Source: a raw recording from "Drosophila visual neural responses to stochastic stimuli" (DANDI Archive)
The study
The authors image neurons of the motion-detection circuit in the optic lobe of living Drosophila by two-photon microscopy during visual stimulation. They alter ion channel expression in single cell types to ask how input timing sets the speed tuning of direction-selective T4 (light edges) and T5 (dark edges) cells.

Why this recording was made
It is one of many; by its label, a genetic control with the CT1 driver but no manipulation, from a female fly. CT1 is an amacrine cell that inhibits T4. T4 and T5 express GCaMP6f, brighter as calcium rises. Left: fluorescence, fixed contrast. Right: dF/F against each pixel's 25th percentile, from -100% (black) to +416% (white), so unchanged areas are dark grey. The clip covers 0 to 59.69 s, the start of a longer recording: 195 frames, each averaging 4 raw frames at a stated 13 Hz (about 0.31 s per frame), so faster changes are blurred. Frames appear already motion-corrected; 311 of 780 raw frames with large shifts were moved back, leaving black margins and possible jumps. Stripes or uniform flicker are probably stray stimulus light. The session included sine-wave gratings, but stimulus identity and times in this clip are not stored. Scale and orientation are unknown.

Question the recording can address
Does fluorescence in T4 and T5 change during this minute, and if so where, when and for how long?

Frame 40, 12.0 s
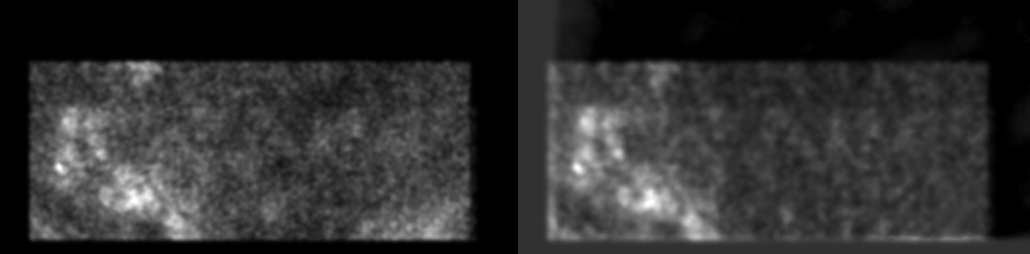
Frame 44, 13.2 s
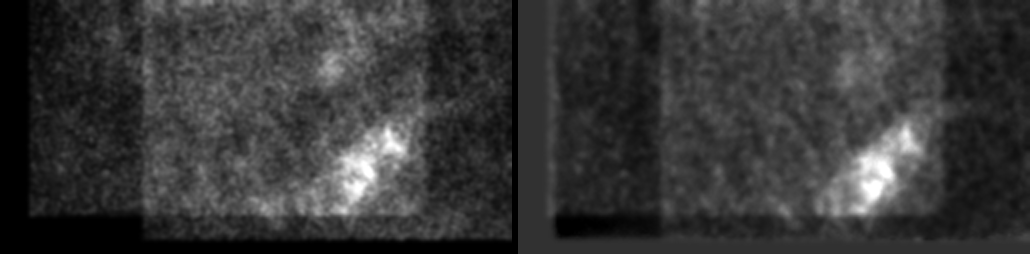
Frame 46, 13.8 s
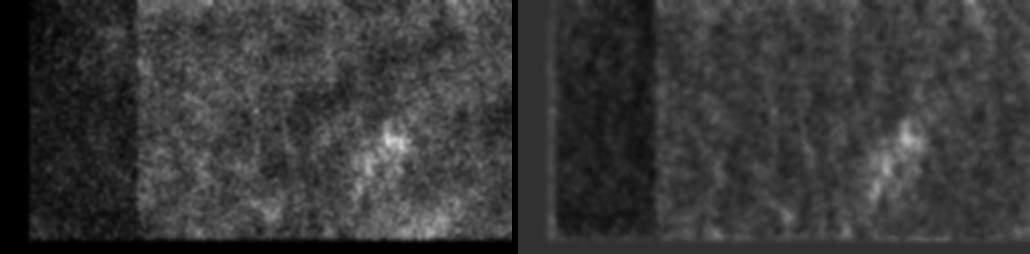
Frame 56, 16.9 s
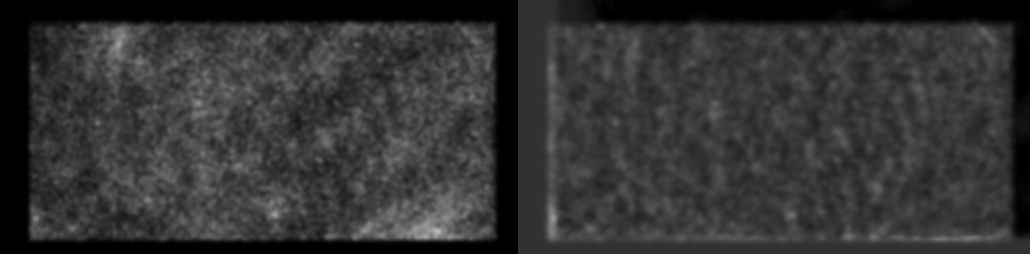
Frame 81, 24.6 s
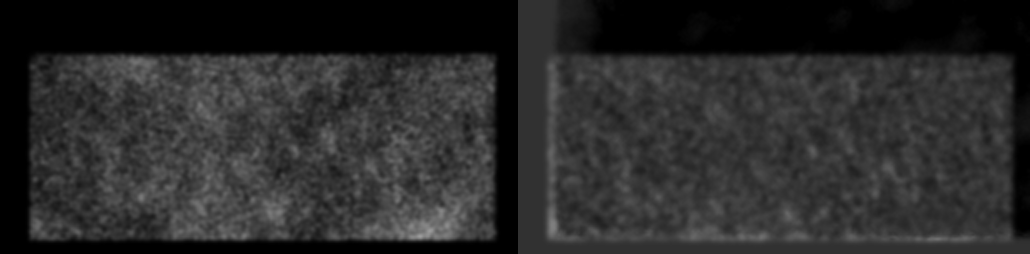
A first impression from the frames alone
The missing margin lies on the side opposite the active processes, as if the stored alignment chased calcium. Seen: with activity low and near the border group (12.0 s) the upper and far-side margins are lost. With activity at the opposite lower part (13.2-13.8, 25.5-25.8 s) the margin on the border-group side is lost. With activity high (33.5-33.8, 45.8 s) the lower margin is lost, and with activity low again (35.1 s) the upper one is lost. Inference: if the original motion correction pulled the bright cluster toward the middle of its template, the opposite side would fall off the frame and stay blank once the shift was undone. The direction of each loss is stronger support for alignment misled by activity than its timing alone, and it argues against real brain motion. It would matter for any analysis with fixed regions on the stored frames.

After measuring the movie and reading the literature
Flashing neurons probably misled stored image alignment
In this fly-brain recording, large jumps in the stored image alignment happen mostly while neurons flash and, where it can be tested, the tissue stays still, but a pull of each flash toward the picture's centre fits only 5 of 10 bursts.

T4 and T5 cells flash in bursts when calcium rises. In this recording the stored images also jump; after the jumps were undone, blank strips mark lost tissue. The first reader saw each strip on the side opposite the flash and inferred an alignment that drags bright cells to the middle.

Against that claim: only 5 of 10 bursts fit. Frames 43-44 lose the right side while activity is on the right. Frame 192 loses the left side, hiding a border group that is bright before and after. Two bursts are ambiguous, and frames 80-81 jump with no visible flash. A blank strip also cannot show activity, so part of the pattern is circular. With strips filled from neighbouring frames, and 80-81 left out because filling borrowed activity for them, 15 of 19 frames lean the claimed way (p=0.009), but frames within a burst are not independent, and over 8 bursts p=0.22. The stored shifts bring activity little nearer the centre: 60 to 58 px, or 57 to 49 px without 80-81.

What holds is the timing. In the main movie 19 of 29 shifted frames are active, and no time rotation matched this; the shifted fraction climbs to 0.80 in the most active frames. One of five other movies repeats the timing, with 33 of 35 frames, though without the rise with activity. Two have short bursts not beyond chance, and two have too few jumps to test.

The tissue did not make these jumps where that can be tested. In the 4 of 10 bursts that lost the right or top, the opposite scan edges stay fixed and landmarks stay within 3 px. In 3 bursts of a second movie edge and landmarks keep together to within a few px. For left and bottom losses the telling edge is off the canvas.

Cause is untested. Flashes likely misled a correlation with a low-contrast template, but quiet frames jump too and strong activity in frames 31-38 causes none. Simulated alignment with guessed templates did not reproduce the shifts, and synthetic bright spots did not generally move to the centre.

The clip's move-back step drew the strips and averaging made the half-dark bands; the shifts were in the stored frames already. PatchWarp (PMC9142688) already names changing calcium brightness as a problem for template correlation. The source paper could not be opened. This is a processing artefact, not biology; fixed regions on the stored frames would be displaced during some responses unless the authors handled it.

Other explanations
1. Alignment pulls the active cluster to the frame centre (the reader's mechanism), about 15%. For: 5 of 10 bursts; frame-level cosine 0.47, p=0.009, without 80-81; other2 RMS distance 67 to 34 px. Against: burst-level p=0.22; bursts 43-44 and 192 contrary; no vertical relation (0.01); synthetic spots gave almost no large shift with quiet or mean templates (0-2 of 45), and with an active template landing sites scattered (SD 86-92 px in x, mean cosine 0.24-0.37). In other2 nearly all loss is on one side, so centring and a fixed template preference cannot be separated.

2. Direction produced by masking alone: contributes for certain (mask-shuffle mean cosine 0.23 in main, 0.88 in other2); about 35% that nothing directional remains. Compatible with the best explanation.

3. Real brain movement, correctly compensated: about 3% for right/top-loss bursts; not excluded for left- and bottom-loss bursts, about 10% there. Movement of a few px is possible.

4. A stimulus-linked event such as stray light, not the flash, misled the alignment: about 10%. Stimulus times are not stored.

5. Clip making. The move-back step made the displayed strips, and 4-frame averaging made the half-dark bands and mixed shifts. Neither creates the stored shifts: if frames had been moved without need, landmarks would be displaced, and they are not.

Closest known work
Nearest, opened: PMC9142688 (PatchWarp; passages read). Same: it states that changing calcium levels alter relative brightness and can affect the template-target correlation, and it normalises local intensity to resist this. Different: a general remark for cortical patchwise affine registration; the passages read have no fly data, blank margins or direction of error. Left as new: only a worked example in 2 fly recordings of large jumps timed to activity; no new principle.
PMC6305597 (real-time motion correction; passages read): template-correlation alignment with shifts capped at 1/4 of the image; activity-driven error not treated in passages read.
PMC5559509 (particle tracking; passages read): real displacement of regions; activity-driven misalignment not in passages read.
PMC9518861 (abstract only): real motion creating false signals; a different problem.
Searches in checks returned nothing on loss opposite to the active site.

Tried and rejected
First loss estimate normalised by a frame percentile and gave false right loss in frame 115; replaced in a check. Frame 114 still got a false right loss of 60 in a check and was set by hand to top 44 later. The a check rotation test used hand-picked bursts; a check repeats it automatically with the same outcome. A check returned no output. The 'storedshifted' template with phase correlation matched 28 of 29, but contains the same moved frames, so it is circular and discarded. Convergence on one landing point was not found in main (spread x 54 to 48, y 24 to 31 px). Simulations use smoothed 4-frame averages with filled gaps, so their failure cannot rule a method in or out.

